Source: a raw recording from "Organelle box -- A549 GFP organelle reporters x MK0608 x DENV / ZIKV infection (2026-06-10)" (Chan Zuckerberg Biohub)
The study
Live A549 human lung adenocarcinoma cells carrying a GFP organelle marker and an mCherry virus reporter are imaged with or without dengue or Zika virus, and with MK-0608 (an inhibitor of viral genome replication) or its solvent DMSO.

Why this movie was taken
It is one of 16 fields of well C2, dengue virus with DMSO; companion movies with this marker cover uninfected cells and the drug arms. Fields of one well may overlap and are not independent replicates. Top left: GFP-TOMM20 (mitochondrial outer membrane), a maximum projection that may not span the cells' whole depth. Top right: label-free phase, one plane. Bottom left: mCherry reporter pAL40, a dengue infection sensor; from general knowledge, not the record, such sensors are anchored in the endoplasmic reticulum and move into the nucleus when the viral protease cuts them. Bottom right: merge, GFP green, mCherry magenta. Spinning-disk confocal, 0.352 µm per pixel, gamma 0.7, fixed contrast; the brightest parts can saturate. Only 4 frames, at 0, 6, 12 and 18 h after the first; filming began a few hours after virus was added, dose not given. Cells can move, divide or detach unseen between frames. Bleaching, drift and focus are uncorrected.

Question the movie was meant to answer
In dengue-exposed cells without the drug, do the sensor's location and brightness, the mitochondria and the cells change over 18 h, and if so how and when?

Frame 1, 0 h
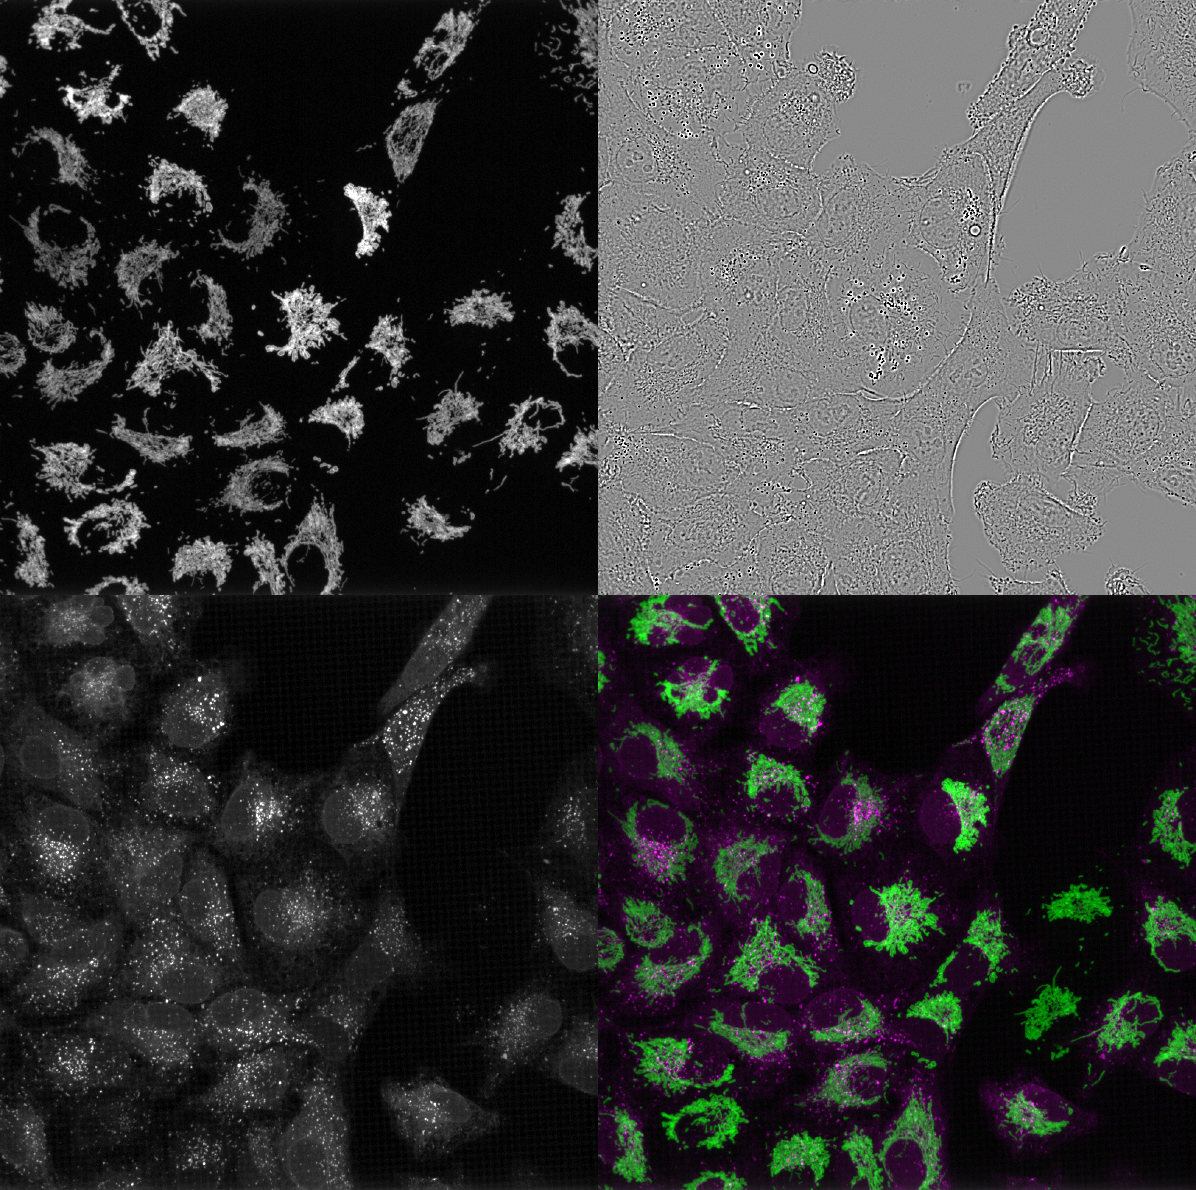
These A549 lung epithelial cells are a flat, still-adherent sheet with an open gap, and a few hours after dengue was added they look largely intact. From other work, dengue enters by endocytosis, and its RNA genome is translated and copied on endoplasmic reticulum membranes. The viral protease NS2B3 made there should cut the ER-anchored sensor and free mCherry to enter the nucleus. With only DMSO present, nothing blocks genome replication.

At this point the sensor shows no nuclear accumulation. It forms bright puncta clustered beside the nucleus over a dim, partly reticular haze, and it traces a thin rim around many nuclei, as expected of a protein held in the ER and the nuclear envelope continuous with it. The nuclei inside those rims are faintly and evenly lit. Uninfected cells in this experiment have the same faint nuclei, so this is a baseline rather than evidence of early cleavage. The puncta are probably lysosomes holding acid-resistant mCherry, or reporter aggregates; uninfected cells have them too. Sensor level varies, and two cells beside the gap carry TOMM20 but almost no mCherry, so they could not report infection.

TOMM20 outlines dense networks of tubular mitochondria, gathered as crescents or caps on one side of the nucleus with a few strands reaching outward. Most nuclei are oval, but at least two cells already have multilobed nuclei arranged around a central cluster of puncta, so lobing precedes any sensor response. Some cells hold refractile granules, perhaps lipid droplets or vacuoles, which uninfected cells also contain.

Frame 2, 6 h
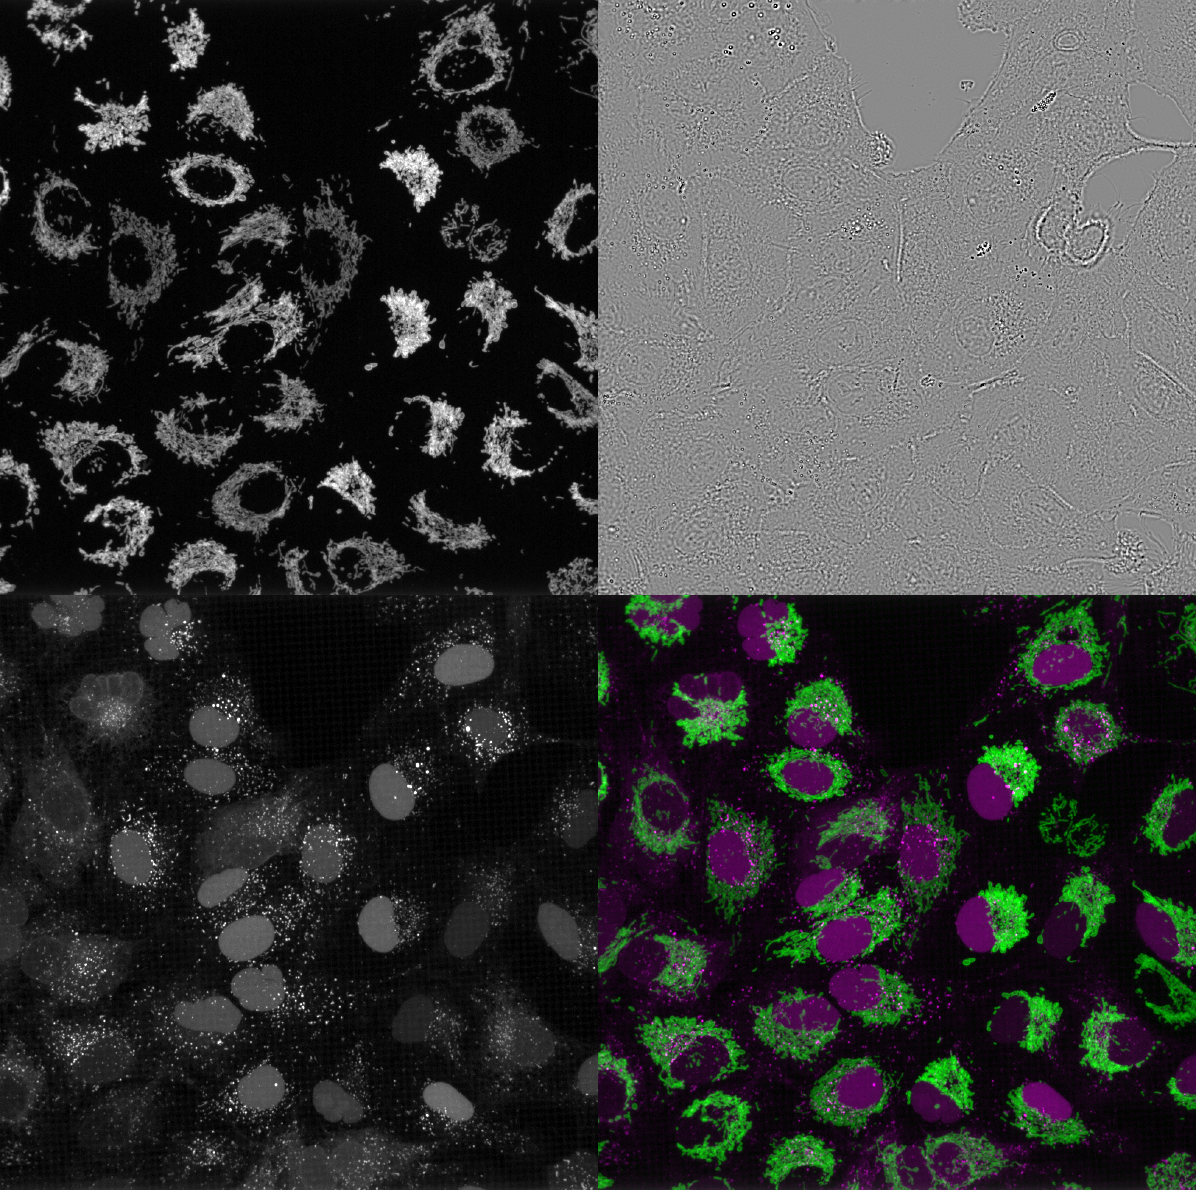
Dengue's protease has probably become active in many of these cells, because the sensor has moved into their nuclei. Roughly half now have evenly filled mCherry nuclei, far brighter than the 0 h baseline, while the haze around them has thinned, as expected if NS2B3 cuts the ER anchor. That would mean viral polyprotein is being made. Neighbours that keep a diffuse cytoplasmic signal and a dim nucleus may be uninfected or at an earlier stage, so the response is cell by cell. The perinuclear puncta persist, fitting a separate, probably lysosomal or aggregated pool.

Nuclear-positive cells keep tubular mitochondria, some ringing the nucleus and others capped to one side with stubbier tubules. Negative cells show similar arrangements, so no infection-specific remodelling is clear.

The cells remain spread and have closed much of the gap. Beside it, a rounded pair with two small TOMM20 networks is probably a recent division; it carries almost no mCherry, so its infection status is unknown.

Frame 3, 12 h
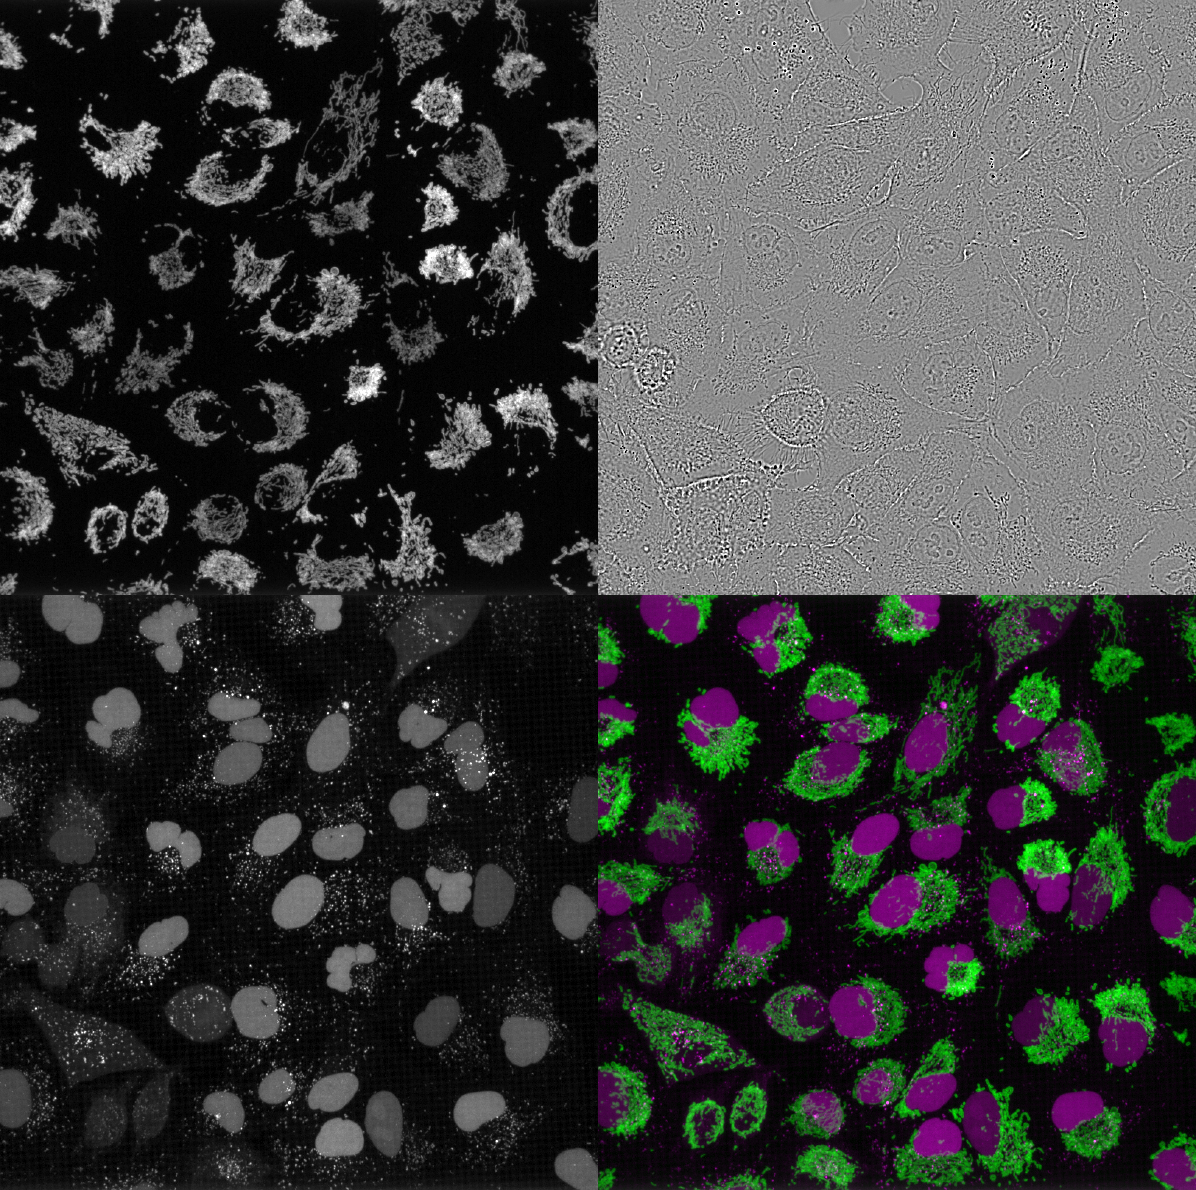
Dengue protease activity has probably spread to most cells. Evenly filled mCherry nuclei are now the majority, roughly three quarters of reporter-expressing cells, and a typical positive nucleus is about 1.4 times as bright as at 6 h, over a thinner cytoplasmic haze. This fits continued NS2B3 cleavage both within cells already responding and in cells newly reaching the detectable stage, though late first-round infection and cell-to-cell spread cannot be separated. A cluster of neighbouring cells and a few scattered ones still hold diffuse sensor, so the response remains uneven.

The mCherry that now fills the nuclei also makes their outlines easier to see. Several are notched or lobed, with tubular mitochondria packed against the indentation, sometimes around a TOMM20-poor centre. Such nuclei were present at 0 h and occur in uninfected wells, and strongly indented nuclei are not measurably more frequent than at 6 h, so this is not yet a sign of infection. In Zika-infected cells a perinuclear replication compartment can bend the nucleus into a bean shape, but dengue formed that compartment more slowly [PMC8699624]. Many mitochondrial networks occupy less area than at 6 h as the sheet fills, while their tubules are no shorter, so fragmentation is not evident.

The gap is almost closed, with no widespread detachment. Paired small cells with little nuclear sensor are probably recent daughters, so division may continue among less responsive cells.

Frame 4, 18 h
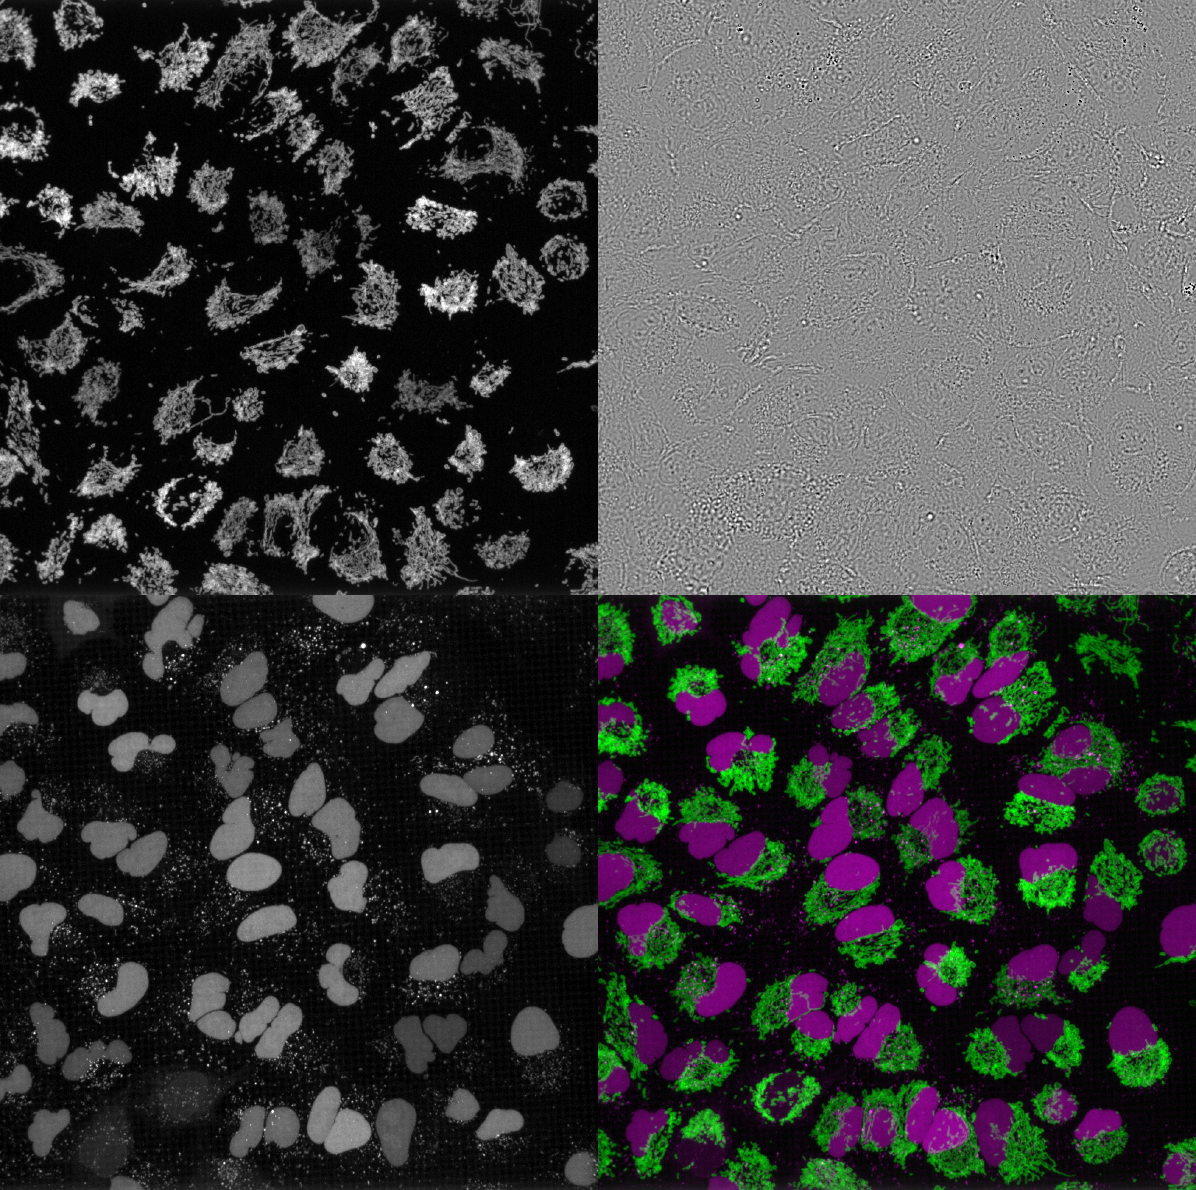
Nearly every reporter-expressing cell now probably contains active dengue protease: mCherry fills its nucleus, and only a few cells, mostly grouped together, keep a diffuse cytoplasmic sensor. Typical positive nuclei are only slightly brighter than at 12 h, so cleaved mCherry may be nearing a balance between production and loss in many cells. The number of positive nuclei rose by about twenty, roughly twice what the ten or so unresponsive cells seen at 12 h could supply by conversion alone. Much of the rise therefore came with more cells in the field, through division, arrival or both. The perinuclear puncta have become clearly dimmer as well as more scattered.

Many nuclei are kidney-shaped or multilobed, with TOMM20 networks packed into the concave side, often around a mitochondria-poor centre. Across the measurable nuclei, strong indentation is at most modestly commoner than at 6 h, and typical nuclei are smaller in area as the sheet becomes denser. A perinuclear replication compartment or the centrosome and its microtubules could occupy the hollow, but neither is labelled; lobed nuclei also occur in uninfected wells, so crowding or ordinary A549 variation may suffice. Mitochondria are often compact caps yet remain tubular, without general fragmentation.

The sheet is denser, without widespread rounding or detachment. Closely paired nuclei of matching brightness suggest that responding cells may divide too, though migration or binucleate cells could also explain them. Softer phase focus prevents judging granules.

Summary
In dengue-infected cells, viral RNA is translated and copied on endoplasmic reticulum membranes. The NS2B3 protease made there should cut the sensor's anchor, freeing mCherry to enter the nucleus. At 0 h these A549 cells held the sensor as perinuclear puncta, dim haze and nuclear rims, with only faint nuclear signal. By 6 h roughly half had evenly filled nuclei, about three times brighter than at baseline, over a thinner haze. By 12 h about three quarters of reporter-expressing cells were positive and typical positive nuclei were brighter again; by 18 h nearly all were positive, with little further brightening. In another dengue sensor line, nuclear entry began about 8 h after infection and was half complete near 14 h [PMC9640912], a compatible pace. Up to 12 h the response grew by recruiting cells and by brightening; afterwards much of the rise in positive nuclei accompanied a rise in cell number.

Mitochondria stayed tubular and became more compact as the sheet filled. Lobed nuclei were conspicuous once filled with mCherry but existed from 0 h. The sheet closed its gap, and visible cells rose from about 40 to about 65 through division, arrival or both. Widespread rounding or detachment was not seen, so the cells tolerated this stage without obvious mass death.

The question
Largely answered for the sensor. Its nuclear signal rises between 0 and 6 h, and most cells show it by 12 h and nearly all by 18 h. Two uninfected DMSO fields, from one well, keep a cytoplasmic sensor and faint nuclei for all 18 h, while another field of this dengue well repeats the shift, so infection is the best explanation. In two dengue fields with MK-0608, also from one well, the shift came later and was less complete by 18 h but still occurred, which fits delayed rather than abolished replication. With one well per arm and unequal starting density this is suggestive, and six-hour gaps hide each cell's onset.

The mitochondria do not give a clear infection-specific change: tubules do not shorten, and similar compact caps occur in crowded uninfected cells. Dengue can impair mitochondrial fusion in A549 cells [PMC4696832], but no general fragmentation appeared here. Nuclear lobing cannot be credited to dengue. Mitochondrial function and infection of reporter-poor cells are not reported, and detached cells could be missed.

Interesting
1. Lobed nuclei often curve around a TOMM20-poor pocket. A replication compartment or the centrosome may sit there, and Zika bends nuclei this way [PMC8699624]. However, lobed nuclei were present at 0 h and in uninfected wells, and strong indentation did not rise clearly from 6 to 18 h. Partly, nuclear mCherry may simply reveal them. Stain double-stranded RNA, NS3, pericentrin and lamin, and score density-matched uninfected nuclei with a chromatin dye.

2. Perinuclear mCherry puncta lose about 45% of their summed signal by 18 h, although cell number rises. The uninfected fields lose only about 5%, so bleaching alone is an unlikely explanation. If the puncta are lysosomal, where mCherry freed from a fusion can survive [PMC3931630], cleavage may divert newly made reporter to the nucleus before it reaches them. Confidence is moderate, because their identity is not shown. Co-label LAMP1, measure puncta per tracked cell, and use a noncleavable sensor.

3. Between 12 and 18 h the gain in positive nuclei exceeds the unresponsive cells available to convert, and positive nuclei often sit in matched pairs. Infected cells may keep dividing, passing virus and freed mCherry to daughters, which would raise the positive count without new infection. Confidence is low to moderate, because arrival from outside the field could contribute and no division was followed. Image every 10 minutes with a chromatin marker and trace lineages.

